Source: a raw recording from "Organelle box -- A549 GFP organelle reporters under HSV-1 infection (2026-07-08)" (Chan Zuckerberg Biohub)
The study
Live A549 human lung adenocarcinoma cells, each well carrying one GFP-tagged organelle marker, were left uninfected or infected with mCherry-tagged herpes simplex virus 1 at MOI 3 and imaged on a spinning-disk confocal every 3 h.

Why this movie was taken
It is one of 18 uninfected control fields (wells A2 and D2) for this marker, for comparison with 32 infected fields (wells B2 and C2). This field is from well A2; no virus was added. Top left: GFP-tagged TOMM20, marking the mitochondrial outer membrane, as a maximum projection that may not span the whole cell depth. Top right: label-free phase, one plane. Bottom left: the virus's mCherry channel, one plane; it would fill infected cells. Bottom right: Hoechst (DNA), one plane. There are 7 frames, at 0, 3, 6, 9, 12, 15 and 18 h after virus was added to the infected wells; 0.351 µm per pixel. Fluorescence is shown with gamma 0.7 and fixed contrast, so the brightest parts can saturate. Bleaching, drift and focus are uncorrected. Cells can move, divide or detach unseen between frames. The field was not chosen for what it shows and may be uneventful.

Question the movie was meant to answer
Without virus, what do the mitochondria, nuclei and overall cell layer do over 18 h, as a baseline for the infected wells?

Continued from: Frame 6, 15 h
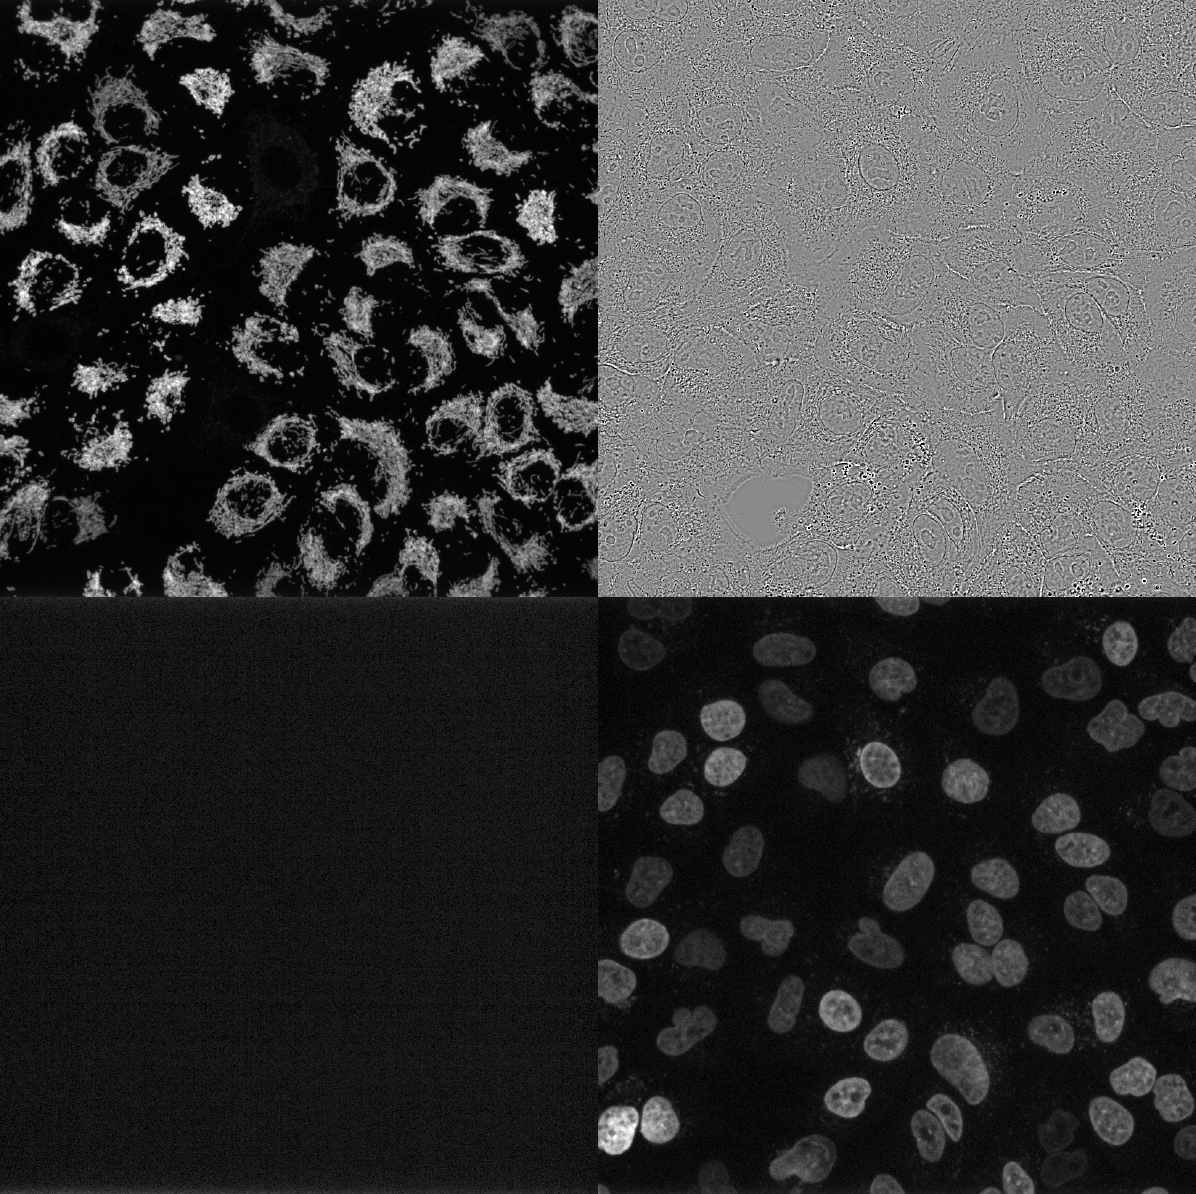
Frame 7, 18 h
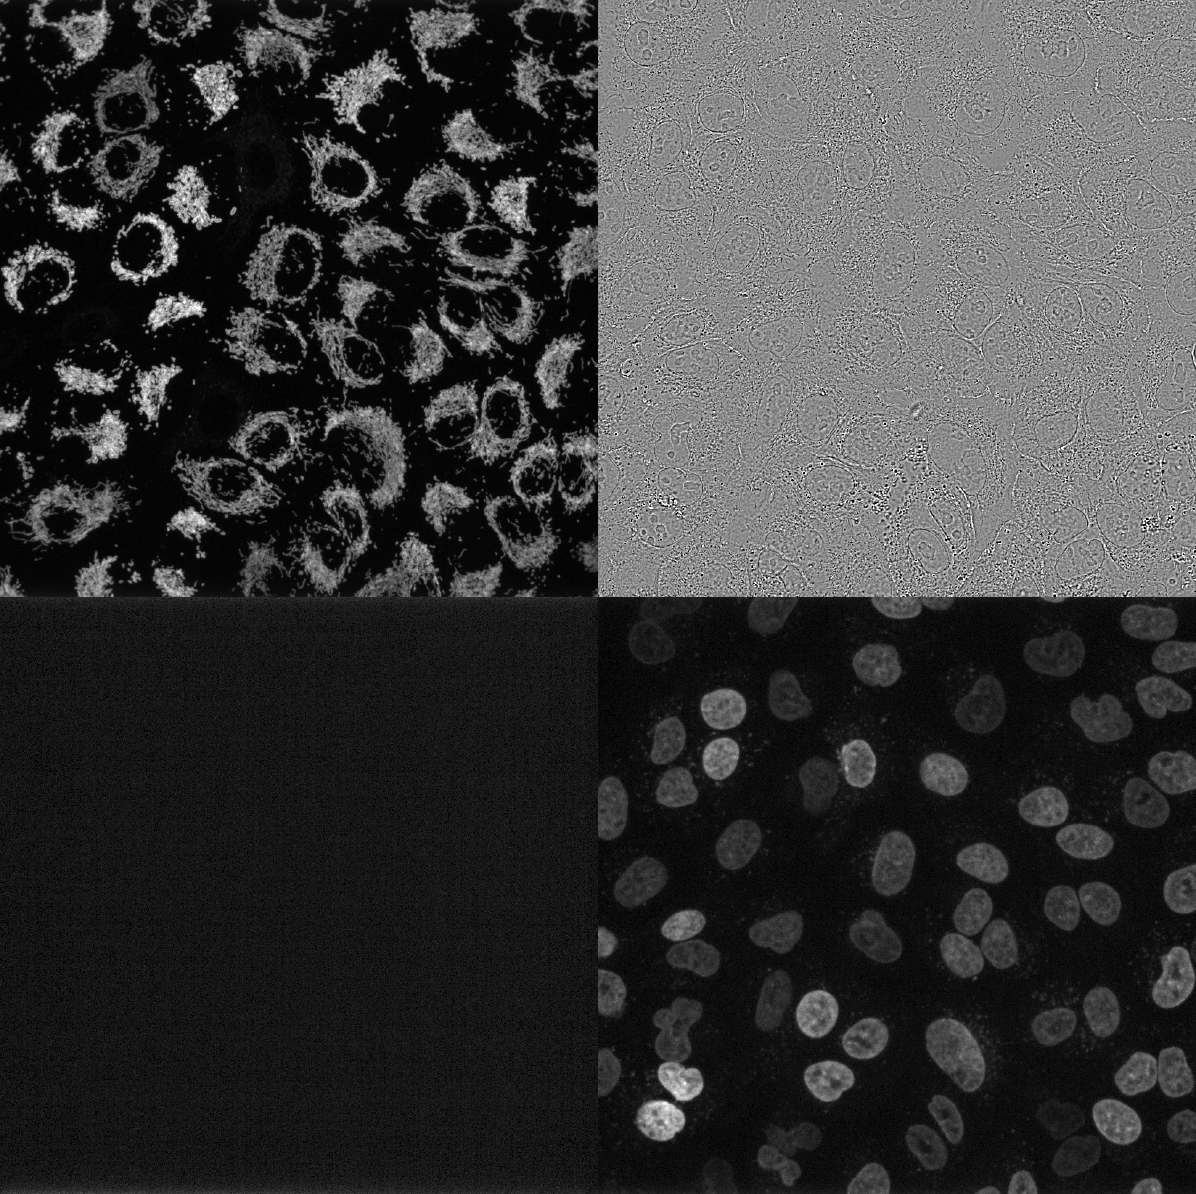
The layer has become confluent: cells have sealed the last hole, and its former site now holds continuous cytoplasm. The bordering cell on its right stretched into the space, and its mitochondrial ring became a long, oblique net of tubules. Two adjoining cells on its left moved in by roughly 15 µm. A low-GFP cell also migrated about as far, so confluence has not stopped movement.

Division probably continues at a low rate. Just below the former hole, one large, already lobed nucleus has been replaced by two smaller, lobed ones with mitochondrial caps on their outer sides, probably an unseen mitosis, though parts of a multilobed nucleus drawing apart would look similar. No cell is clearly mitotic now.

Most mitochondria remain tubular, but in one upper-left cell they are short and wide enough for TOMM20 to outline hollow profiles. Similar profiles were present in this area at 0 h, so this is a standing difference between cells rather than a late change. Its cause is unknown, but it occurs without virus. Overall, the baseline is proliferation, migration and gap closure, with varied mitochondria, frequent lobed nuclei and an empty mCherry channel.

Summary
These A549 cells run an epithelial growth programme in which division adds cells, while spreading and crawling carry them into open substrate. At 0 h they formed islands, with tubular mitochondria ringing or capping their nuclei. From 0 to 12 h, cells repeatedly rounded up, divided and reflattened. A metaphase cell at 6 h had become two interphase cells by 9 h, an anaphase pair at 9 h had finished by 12 h, and a 12 h metaphase cell had divided by 15 h. At these divisions mitochondria dispersed around the spindle region, entered both daughters, and usually gathered to one side again within 3 h. This probably secures inheritance and then rebuilds microtubule-based positioning. Clear mitoses were absent at 15 and 18 h, although one late division is likely. Nuclei in the field rose by about half, from roughly 47 to 70, with some probably entering from outside. Open substrate fell from about 27% of the field to none, and the last gap sealed between 15 and 18 h. The mCherry channel stayed empty.

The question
The movie answers clearly for the cell layer: without virus it proliferates, moves and becomes confluent, with no evident death (compare 0, 9, 15 and 18 h). Nuclei typically stay oval with textured chromatin, but lobed nuclei occur throughout, and one nucleus carries an attached bud from 0 to 18 h. Compact chromatin here belongs mainly to mitosis (0, 6, 9 and 12 h). Hoechst fades across the whole field: nuclei followed without division lost about a third to two thirds of their mean signal. For mitochondria the answer is partial. Most networks stay tubular and perinuclear, and overall mitochondrial width does not change; short, wide, sometimes hollow-looking mitochondria occur in some left-side cells from 0 h onward. Projection depth, focus and flattening limit shape comparisons, and TOMM20 says nothing about function. Sampling every 3 h misses divisions, and one field cannot give the control population's range.

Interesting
First, Hoechst dims without virus, in undivided nuclei as well as daughters, and two other control fields fade similarly. Bleaching, dye loss and flatter nuclei could all contribute. Division may add halved DNA content, but the dimmest daughters (6 and 9 h) came from mothers already dimmer than most nuclei, and later daughters were close to the field's typical level. I am confident of the fading, not its cause; integrated intensity in z-stacks with an H2B reporter would separate these. Dimming alone should not be read as viral chromatin change in infected wells.

Second, one daughter of the 9 h anaphase has a lobed nucleus at 12 h and it is strongly lobed at 18 h. Missegregation or uneven envelope reassembly could cause this. The link is fairly secure, the cause is a guess; faster imaging of H2B with lamin would test it.

Third, mitochondria look somewhat wider in brightly GFP-labelled cells, at most time points rather than only late. The association is weak, isolated mitochondria do not consistently show it, and brightness itself can inflate apparent width. Excess TOMM20 tag could alter mitochondria, or crowding could brighten them. Confidence is low; compare GFP level with length, and untagged cells stained for TOMM20.

